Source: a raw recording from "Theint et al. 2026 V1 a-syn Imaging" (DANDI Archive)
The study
Lewy body dementias involve alpha-synuclein aggregates in cortical neurons and impaired visual perception. The authors inject primary visual cortex (V1) of Thy1-jRGECO1a mice with alpha-synuclein pre-formed fibrils, which seed aggregates, or a control solution, then image the awake mice through a cranial window over the following months.

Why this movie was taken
It is one of many recordings made to compare spontaneous and visually evoked activity; nobody chose it for what it shows. Male mouse 123, awake and head-fixed, 7 months after injection (fibrils or control not stated), upper layers of V1, 89 µm deep. Left: fluorescence of the red calcium indicator jRGECO1a, brighter when neurons and their processes fire; it does not report aggregates. Right: same field, dF/F above each pixel's 30th percentile, black 0% to white +60%; faint flickering grain is photon noise. By protocol, gratings drifting in one of 8 directions were shown to the opposite eye for 1 s, with 3 s of gray between; onset times and directions are unknown. The clip is a 59.6 s excerpt, 150 frames, each averaging 4 raw frames (0.4 s per frame), smoothed and rigidly aligned; motion in depth remains. Pixels 1.1 µm; the view may be rotated or mirrored.

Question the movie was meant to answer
Which cells or processes in this field change in calcium signal during the grating session, when, and is there any repeated timing?

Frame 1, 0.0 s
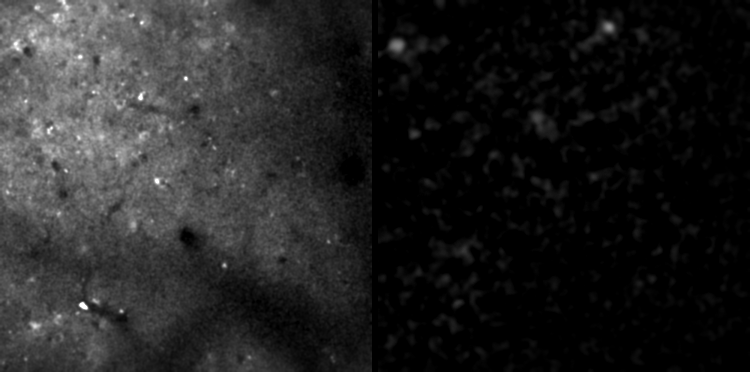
At 89 µm, near the border of layers 1 and 2 in V1, this field is mostly neuropil: apical dendrites and axons of pyramidal neurons, which express jRGECO1a from the Thy1 promoter, with perhaps a few shallow somata. When these cells spike or their dendrites depolarise strongly, calcium enters through voltage-gated channels (and NMDA receptors at synapses), binds the indicator and brightens it. In V1 of anaesthetised Thy1-jRGECO1a mice the signal then falls by half within about 0.11 to 0.18 s (PMC6181368), so a burst can vanish from one 0.4 s frame to the next, while each frame blends nearby spikes. Blood vessels carry no indicator and appear as dark spots and short channels, while the broad dark band is probably the shadow of a larger surface vessel. The sharp bright puncta may be indicator stored in lysosomes, known in these lines (PMC6181368), or autofluorescent lipofuscin; brightness alone does not make them active.

The gratings test whether orientation-tuned input recruits these neurons about every 4 s, against spontaneous and arousal-driven activity.

The network is now mostly quiet. Two compact, roughly soma-sized sites stand above their own baselines, one with a short extension that could be a dendrite, and a fainter elongated patch lies between them in the close-up. The rest is near noise. One frame cannot tell whether these signals are rising or decaying, or whether a grating is on.

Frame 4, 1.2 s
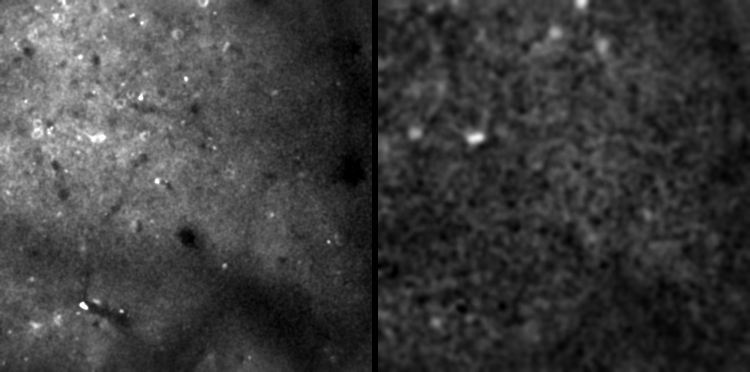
The upper-layer network moves from a brief lull into a broad rise in activity. The two compact sites noted earlier fade within 0.4 s, so they were short-lived. The neuropil dips, then gains about a fifth in fluorescence across nearly the whole field over the next 0.8 s, as expected if many dendrites and axons receive input together. A grating could drive this, as could arousal or movement; one rise without a known onset cannot decide.

Above this background, a small elongated structure with thin processes, probably a soma or thick dendrite, brightens by about half between 0.8 and 1.2 s, and a few other compact sites join it. Two small resting spots already mark its place at 0.8 s, so it was in the plane before it brightened, which favours firing. Ring-shaped profiles also become clearer, fitting shallow somata whose indicator is excluded from the nucleus. A rise in their calcium would do that as well as a change of focus, and the dark vessels, which carry no indicator, keep much the same contrast, so a shift of the brain in depth is not needed to explain the rise.

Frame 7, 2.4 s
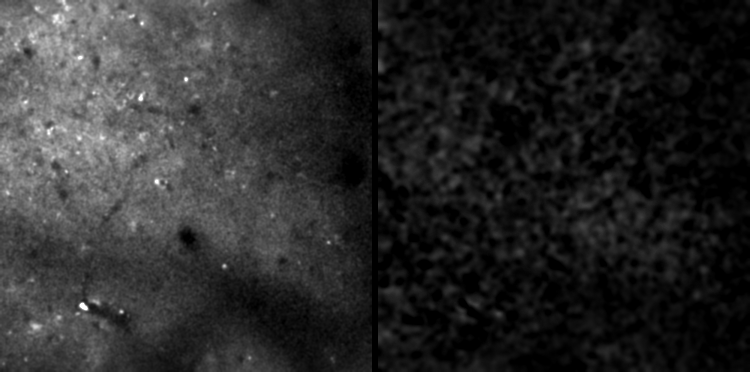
The upper-layer network drops back toward baseline, ending an episode of about 1 s, as expected when shared input stops and calcium is cleared. The elongated soma or thick dendrite grows slightly brighter still at 1.6 s, with a thin process linking it to a smaller spot, while several compact sites elsewhere have already faded. That staggered order probably reflects cells firing at different moments.

Between 1.6 and 2.0 s the structure loses most of its signal and the neuropil dims with it; by 2.4 s neither stands out. Calcium clearance and indicator unbinding are fast enough for this: a signal that halves in under 0.2 s would lose most of its height in one frame once firing ends. The same two small resting spots remain where the structure was, so the cell or dendrite stayed in the plane and fell silent. The animal may have moved, itself often linked to V1 activation, but nothing here reports it. The duration resembles a 1 s grating, but one episode shows no repeated timing.

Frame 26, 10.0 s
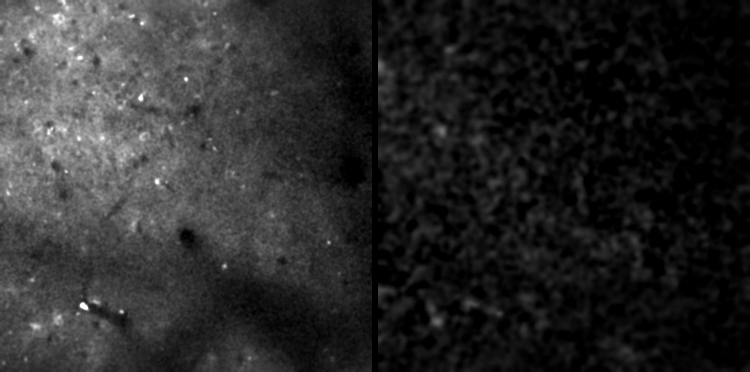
The network breaks up from a shared rise into brief signals at scattered sites, over weaker swings of the neuropil. At 3.6 s almost all the neuropil falls below its baseline, as expected if shared input paused. One site in the upper field stays visible through that dip and is still active at 4.8 s.

At 4.8 s the soma or thick dendrite that fired at 1.2 to 1.6 s responds again, brightening by about 45% in the same place and shape, so it is a cell or branch that can be driven repeatedly. An elongated signal close to it lies beside a thin vessel that blurs at that moment, so refocusing may explain much of that one. By 7.6 s the vessel is clear again, yet three compact sites, one with a short dendrite-like extension, and a fourth farther away rise over quiet neuropil. These are candidates for sparse firing, and the fourth was also active at 4.8 s. A fuzzy, soma-sized body some 40 µm from the bright puncta on the large vessel segment appears faintly at 3.6 s and again at 8.4 to 9.6 s, fading by 10.0 s.

The neuropil rises moderately at 4.8 to 6.8 s and again at 8.8 to 9.6 s. With the first rise near 1.2 s, this spacing is roughly that of the 4 s grating cycle, but three rises of unequal size cannot establish locking.

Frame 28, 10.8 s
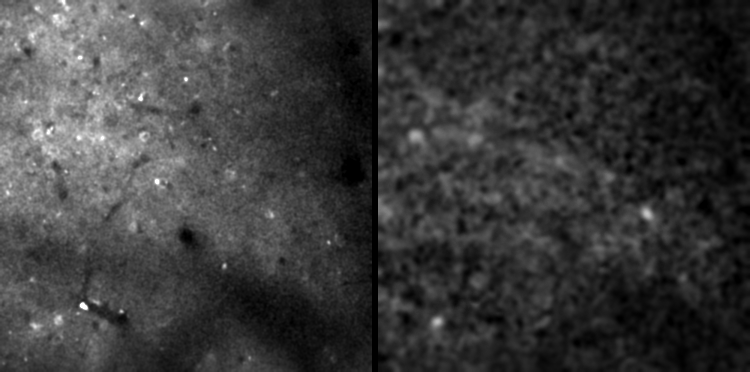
The upper-layer network moves from a lull into another broad rise, with several compact sites standing out above it. At 10.4 s the neuropil sinks further, and within the next 0.4 s it brightens over most of the field, as expected if shared visual or arousal-related input reached many dendrites and axons together.

One of the sites coincides with a ring-shaped profile, so it is probably a shallow soma. Another, well separated, also brightens by about half in raw fluorescence, and the recurring body near the large vessel segment, faint at 10.0 s, is bright again. The soma or dendrite that fired at 1.2 and 4.8 s is only weakly raised. These cells probably fired together: the ring sharpens, but a rise in its own calcium would do that, and the bright puncta that do not follow activity look the same as in the neighbouring frames, so a depth shift is not needed.

This dip followed by a rise resembles the one near 0.4 to 1.2 s. The two peaks lie 9.6 s apart, about two and a half grating cycles, but weaker rises lie between them, so they neither establish nor exclude input every 4 s.

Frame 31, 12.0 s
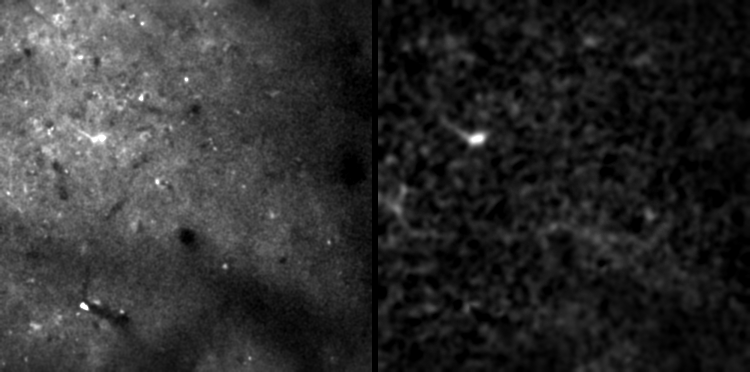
The network leaves its shared rise and returns to sparse activity, with one cell now giving a strong, isolated response. The neuropil falls about half way by 11.2 s, a speed that calcium clearance and indicator unbinding can account for once shared input ends. The well-separated site stays bright through 11.6 s and fades only by 12.0 s, so it outlasts the broad episode and is a good candidate for sustained or repeated firing.

Between 11.6 and 12.0 s, a compact soma or thick dendrite brightens by more than half in raw fluorescence, together with a thin oblique process. A burst of spikes spreading into a dendrite would do this, while the surrounding neuropil stays quiet. It is the same structure that responded at 1.2 to 1.6 s and at 4.8 s, and its small resting spots are visible at 11.6 s, so firing explains the signal better than refocusing. The nearby ring-shaped profile has dimmed since 10.8 s, as expected if that soma's calcium fell. At the field's edge, a small branching structure, probably dendritic, is active from 11.2 s.

The repeating cell's onsets are about 3.6 and 7.2 s apart, near one and two grating cycles but not exact, so some visual drive is possible. A tuned cell would answer only some of the eight directions.

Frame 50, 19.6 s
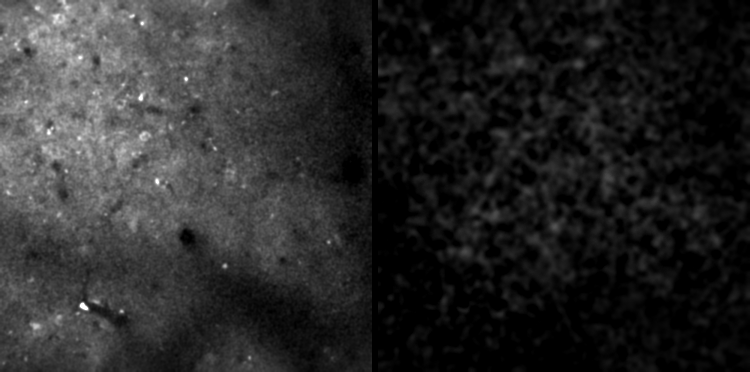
The upper-layer network stays mostly sparse, then builds a rise in which several cells fire together, before dipping, rising once more and quieting. The strongly responding soma or dendrite of 12.0 s is silent by 13.2 s, so that response was brief. At 16.0 s a mid-field triangular body and a more distant one brighten over quiet neuropil.

At 16.4 to 16.8 s the same soma or dendrite fires again, as strongly as at 12.0 s and with the same oblique process, joined at 16.4 s by both of those bodies, and the neuropil climbs to a broad peak at 16.8 s. Shared input driving several cells at once would do this. By 17.2 s nearly everything has fallen to or below baseline, a drop within reach of fast calcium clearance; vessels and bright puncta keep their usual appearance.

A bright spot on the wall of the large vessel segment strengthens at 14.4 and 16.0 s with a dark edge on the punctum beside it. It lies about 45 µm from the body that recurred near 8.8 and 10.8 s, and a small displacement of puncta explains it better than firing.

The neuropil rises again by 18.4 s. Peaks 1.6 s apart cannot both mark grating onsets, but the repeating cell's gap of about 4.4 s between onsets is close to one cycle.

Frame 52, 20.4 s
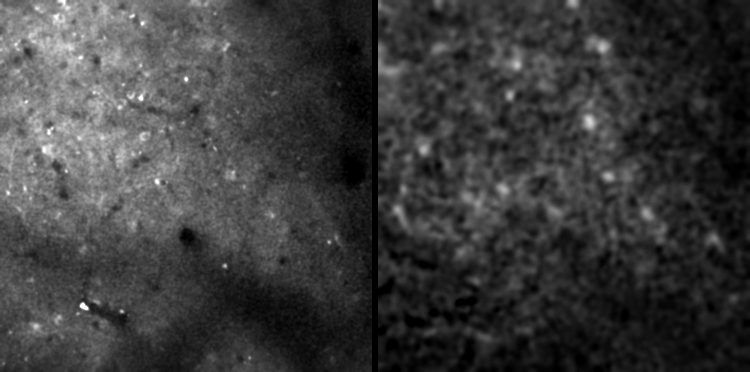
The upper-layer network moves from a dip into another broad rise, recruited in two steps. By 20.0 s the neuropil has risen, and one compact soma or dendritic node brightens with thin processes on either side, as expected if a spike burst or strong dendritic depolarisation lets calcium into a cell and its branches. The nearby thin vessel has changed little by then, which favours real activity. At 20.4 s those processes fade while the node persists, and many scattered compact sites join over still brighter neuropil, fitting shared input plus firing in individual cells.

Dark patches line the large vessel segment at this second step, so signals right beside it may come from a slight displacement. Elsewhere the vessels keep their contrast, so the broad rise does not depend on a shift of the brain.

The rise follows the one at 18.4 s by only about 2 s. Two successive grating onsets cannot explain both, so arousal, spontaneous activity or movement must probably account for at least one.

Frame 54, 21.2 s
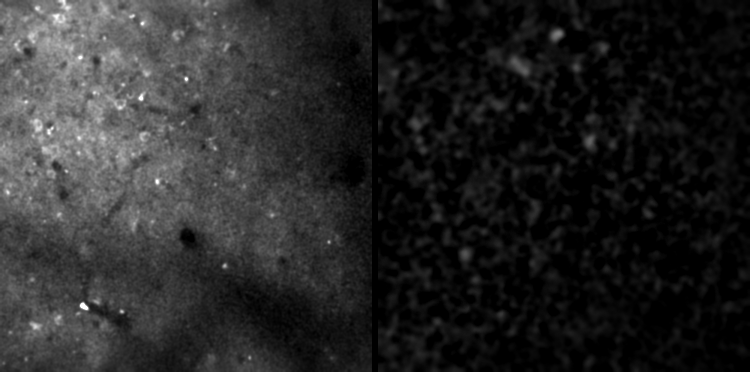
The upper-layer network loses its shared signal within about 0.8 s, while a few cells peak later than the neuropil. At 20.8 s the neuropil is already fading, yet an elongated soma or dendritic segment brightens further and a compact cell across the close-up joins it, gaining about half in raw fluorescence. By 21.2 s the neuropil is near baseline and both have dimmed, fitting brief firing followed by calcium clearance and indicator unbinding.

The compact cell is the better candidate for real activity: its ring-shaped outline is still visible at 21.2 s, so its signal fell without the cell leaving the plane. A second ring-shaped soma appears at 20.8 s and stays raised as the neuropil falls. It was hardly visible at 20.4 s, which fits either a cell that is dim at rest and then fires, or refocusing.

The broad fall needs no movement of the brain: it is slow compared with the indicator's decay, and the vessels keep their usual contrast. The episode lasts about 1 s, like earlier ones, but duration alone cannot tie it to a grating.

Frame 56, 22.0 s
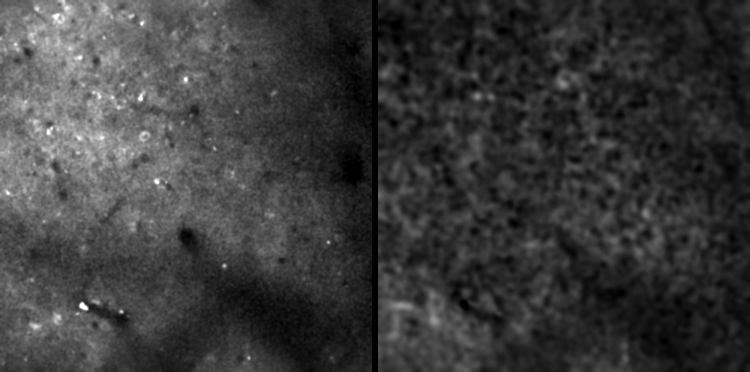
The upper-layer network goes from scattered activity through a brief lull into another broad rise, as large as the one at 20.4 s but with fewer active cells. The compact cells that outlasted the last episode have mostly faded by 21.6 s, fitting the end of brief firing. By 22.0 s neuropil has brightened by about 10% across most of the field with few cells standing out, as expected if shared input reaches many dendrites and axons without strong spiking in these somata.

The clearest local signal lies beyond the large vessel segment, where thin crossing processes, probably dendrites, brighten. A faint rise and one compact site were already there at 21.6 s, so local activity may have begun first. The bright punctum beside the vessel gains a dark edge as the image slips sideways by under 1 µm, which would not raise the neuropil.

The rise comes only about 1.6 s after the one at 20.4 s, too soon for successive gratings to explain both, but 3.6 s after the one at 18.4 s, close to one grating cycle.

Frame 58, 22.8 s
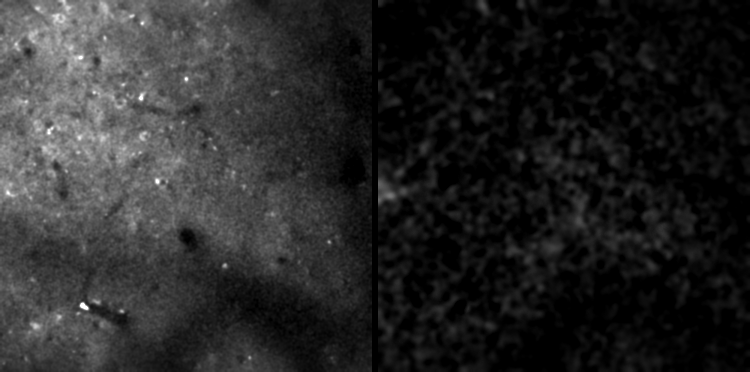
The upper-layer network loses its shared signal in two steps and drops into another lull, while one structure at the field's edge becomes active on its own. By 22.4 s the neuropil has dimmed only modestly, and the crossing processes beyond the large vessel segment have already faded, so any dendritic activity there was brief. By 22.8 s nearly all the neuropil is close to or below baseline, as expected if shared input ends and calcium is cleared.

The edge structure, probably a soma or dendritic branch point cut off by the border, brightens with a short tapering process at 22.4 s and stays raised at 22.8 s. Its persistence against falling neuropil fits local firing, since without further calcium entry the signal should have been lost within a frame. Its outline is also clearer in raw fluorescence at 22.8 s, so some refocusing of this structure remains possible.

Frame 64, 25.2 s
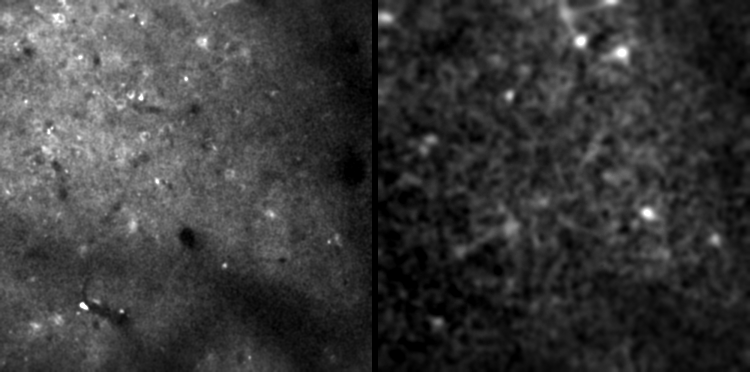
The network stays in a lull for about 2 s while one cell keeps firing with little company, then enters another broad rise. At 23.2 s a compact soma or dendritic node brightens by about 60% together with a tapering process. The process fades by 23.6 s, but the body stays about 40% above its resting level through 24.8 s. Because the indicator loses half its signal in under 0.2 s in other Thy1-jRGECO1a mice, a plateau this long means calcium keeps entering, so the cell probably goes on spiking; faster clearance in the thinner dendrite may add to the difference. Nearby vessels change little, so this is among the better candidates for real activity. The edge structure also stays raised until about 24.0 s, which strengthens the case that it was firing.

At 25.2 s the neuropil brightens across most of the field and the same body reaches about 90% above rest, with a neighbour, a distant site and a branching process. Shared input recruiting cells together would do this, and vessels and bright puncta keep their usual appearance. The rise follows those at 18.4 and 22.0 s by 6.8 and 3.2 s, loosely compatible with a 4 s cycle of input, though the extra rise at 20.4 s does not fit it.

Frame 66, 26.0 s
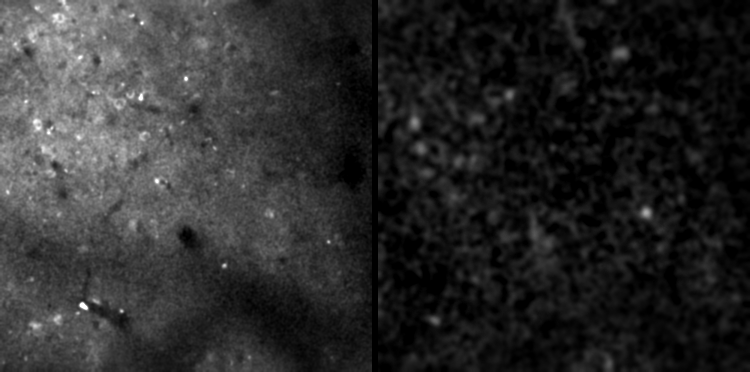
The upper-layer network ends its shared rise within 0.8 s, and individual cells lose their signal at different rates. The neuropil stays high through 25.6 s and sits near baseline by 26.0 s, as expected if common input stops and calcium is cleared.

Of the two neighbouring compact bodies, one loses its focal signal within 0.4 s, leaving only a displaced, elongated trace. Its raw outline also blurs away; rapid clearance in a cell that is dim at rest, or refocusing, could do this. The other fades gradually. The distant cell stays strong through 25.6 s and is weaker but present at 26.0 s, when its outline is still visible as a faint ring. Brief firing followed by clearance therefore explains it better than loss of focus. The branching process has already gone by 25.6 s.

A ring-shaped soma on the far side of the field brightens by about a third at 26.0 s. It is the cell that fired at 20.8 s, so renewed firing is likely, although its outline was hardly visible at 25.6 s and focus may contribute. Nothing here reveals a grating onset.

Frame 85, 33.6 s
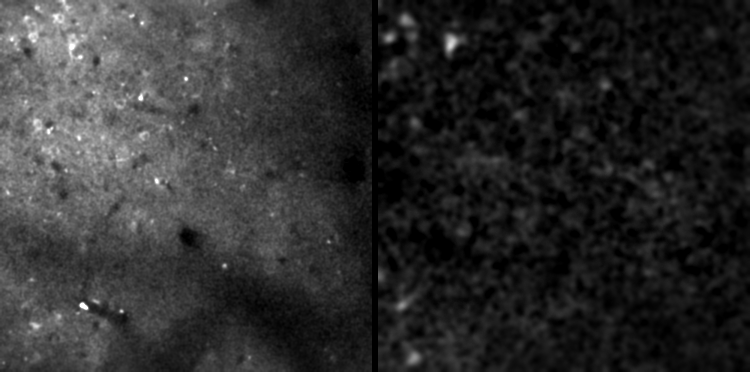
Firing is again sparse and moves from cell to cell, with one soma bursting three times. The ring-shaped soma already raised at 26.0 s is strong at 26.8 to 27.2 s, near baseline by 27.6 to 28.4 s, strongest at 31.6 to 32.0 s, and bright again at 33.2 s. Its raw fluorescence gains half or more each time, and its outline remains at 33.6 s after the signal has largely gone, so repeated spike bursts are probable.

Other cells take turns: one in the upper field is active from 27.2 to 28.4 s, one at the corner near 28.4 s, and one faint at 28.4 s is strong at 30.8 to 31.2 s. By 33.2 s a tapered body, probably a soma with its dendrite, leads a new cluster.

The neuropil rises at 29.6 s, sinks steadily from 30.4 s and reaches its lowest at 32.4 s, below baseline nearly everywhere, while the active soma stands out. Bright puncta keep their contrast through this fall, so fading shared input explains it better than a loss of collected light. The neuropil is raised again at 33.6 s. Rises at 25.2, 29.6 and 33.6 s are 4.4 and 4.0 s apart, close to the grating cycle, and the ring-shaped soma's first two bursts start about 4.8 s apart.

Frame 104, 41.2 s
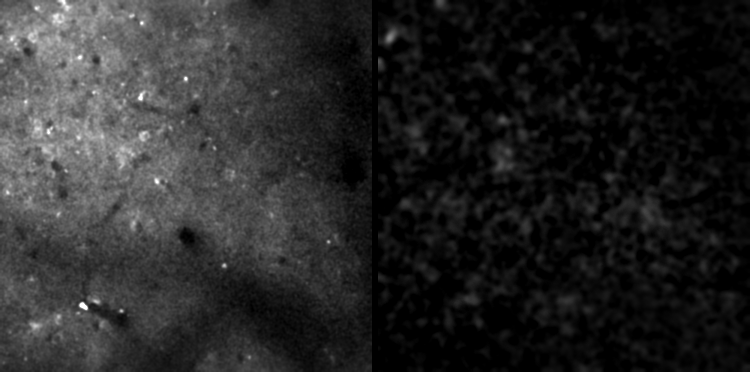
The upper-layer network alternates between modest shared activity and deep lulls, with few cells firing strongly. The tapered body and its cluster are silent by 34.8 s. Almost all neuropil falls below baseline from 35.2 to 36.4 s, recovers by 37.6 s, falls again at 38.8 s and rises at 40.4 s, returning close to baseline by 41.2 s. Bright puncta keep their contrast in these lulls, so pauses in shared input explain them better than lost light or a changed plane.

The neuropil peaks at 33.6 and 37.6 s are 4.0 s apart and the one at 29.6 s was 4.0 s earlier, three rises in a row at the grating interval, which fits input driven by the stimulus. The rise at 40.4 s comes sooner, so other input is probably mixed in. A process-like structure near the large vessel segment lights up at both 33.6 and 37.6 s.

The soma or dendrite with the oblique process, silent or weak since 16.8 s, gives a smaller response at 36.8 s. At 40.0 s one ring-shaped soma brightens by about half while its surroundings stay quiet, then fades by 40.8 s, as after a brief spike burst, although its outline also sharpens and focus may contribute. At 40.4 to 40.8 s a structure at the border is bright.

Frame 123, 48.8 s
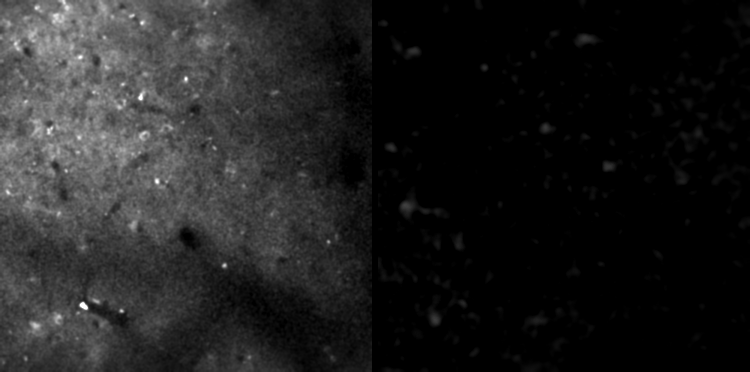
The upper-layer network goes from a shared rise through firing in different cells into a deep lull. The neuropil is raised at 41.6 to 42.0 s, about 4 s after the peak at 37.6 s and so again close to the grating interval. A compact body beside a small vessel then brightens by about half at 43.6 s and is gone by 44.8 s, when a triangular soma, a second compact site and an elongated body with a process are active. The triangular soma is the mid-field cell that fired near 16.4 s. Brief spike bursts in different cells would do this, with calcium entering at least one dendrite.

The neuropil rises only weakly at 46.4 s, then sinks over 2 s to its lowest level of the clip so far at 48.4 s, with slight recovery by 48.8 s. So gradual a fall, with bright puncta keeping their contrast, fits shared input dying away better than a jump in depth or lost light. An elongated structure in the upper field stays raised from 46.4 to 47.6 s against that fall, drops out at 48.0 to 48.4 s and reappears faintly at 48.8 s, so its activity is intermittent.

The body with a process is faintly raised at 46.4 s and again at 48.8 s, so its timing is not a clean 4 s repeat.

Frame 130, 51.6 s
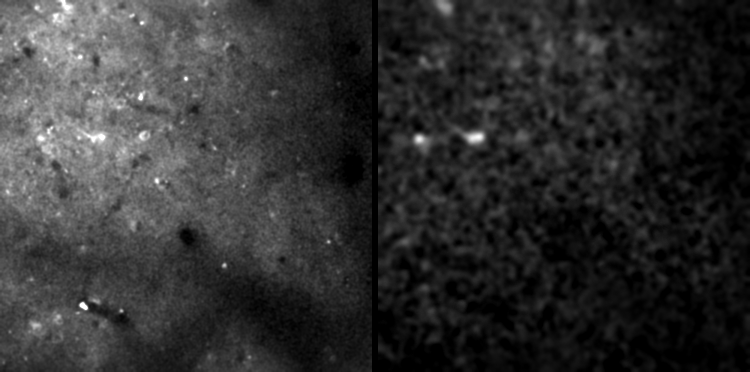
The upper-layer network leaves its lull through a shared recovery, sinks again, then rises broadly as two bodies respond strongly. Neuropil jumps from far below baseline to moderately raised at 49.2 to 49.6 s, about 8 s after the rise at 41.6 s and so two grating cycles later. It is near or below baseline by 50.8 s and recovers first in the upper field at 51.2 s.

There, one compact soma or dendritic node is already faintly raised. Within 0.4 s it brightens by about half in raw fluorescence, with a short oblique process. It is the same structure that responded at 1.2 to 1.6, 4.8, 12.0 and 16.4 to 16.8 s, so a spike burst carrying calcium into a dendrite explains it better than refocusing. A second body beyond the process joins it, at a site already raised at 10.8 s. The two could be cells sharing input or parts of one neuron.

The elongated upper-field structure returns at 51.2 s, after a neighbouring site was active at 49.2 to 49.6 s. The two neuropil rises are about 2 s apart, too close for successive gratings.

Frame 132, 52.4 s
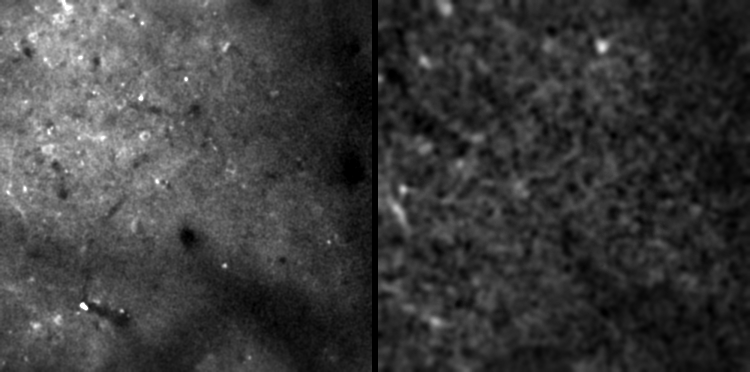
As the two strongly responding bodies fall quiet, other sites in the upper-layer network become active while shared input spreads. The body with the oblique process dims first, at 52.0 s, while its partner stays bright until then; both focal signals are mostly gone by 52.4 s. Brief firing followed by calcium clearance would do this, and the unequal decay slightly favours separate cells. However, a ring-shaped soma sharpens close to the partner's position at 52.4 s, so part of its loss is probably refocusing.

A compact upper-field site, faint at 52.0 s, strengthens in raw fluorescence too, so it is probably a cell or dendrite firing. At the field's edge, an elongated process, probably dendritic, lights up beside a small spot. A ring-shaped soma beyond the large vessel segment is raised only at 52.0 s.

Neuropil is patchy at 52.0 s, then brightens almost everywhere. Because it was already raised at 51.6 s, this may be a second step of one episode rather than a new grating response, with a depth shift perhaps adding signal.

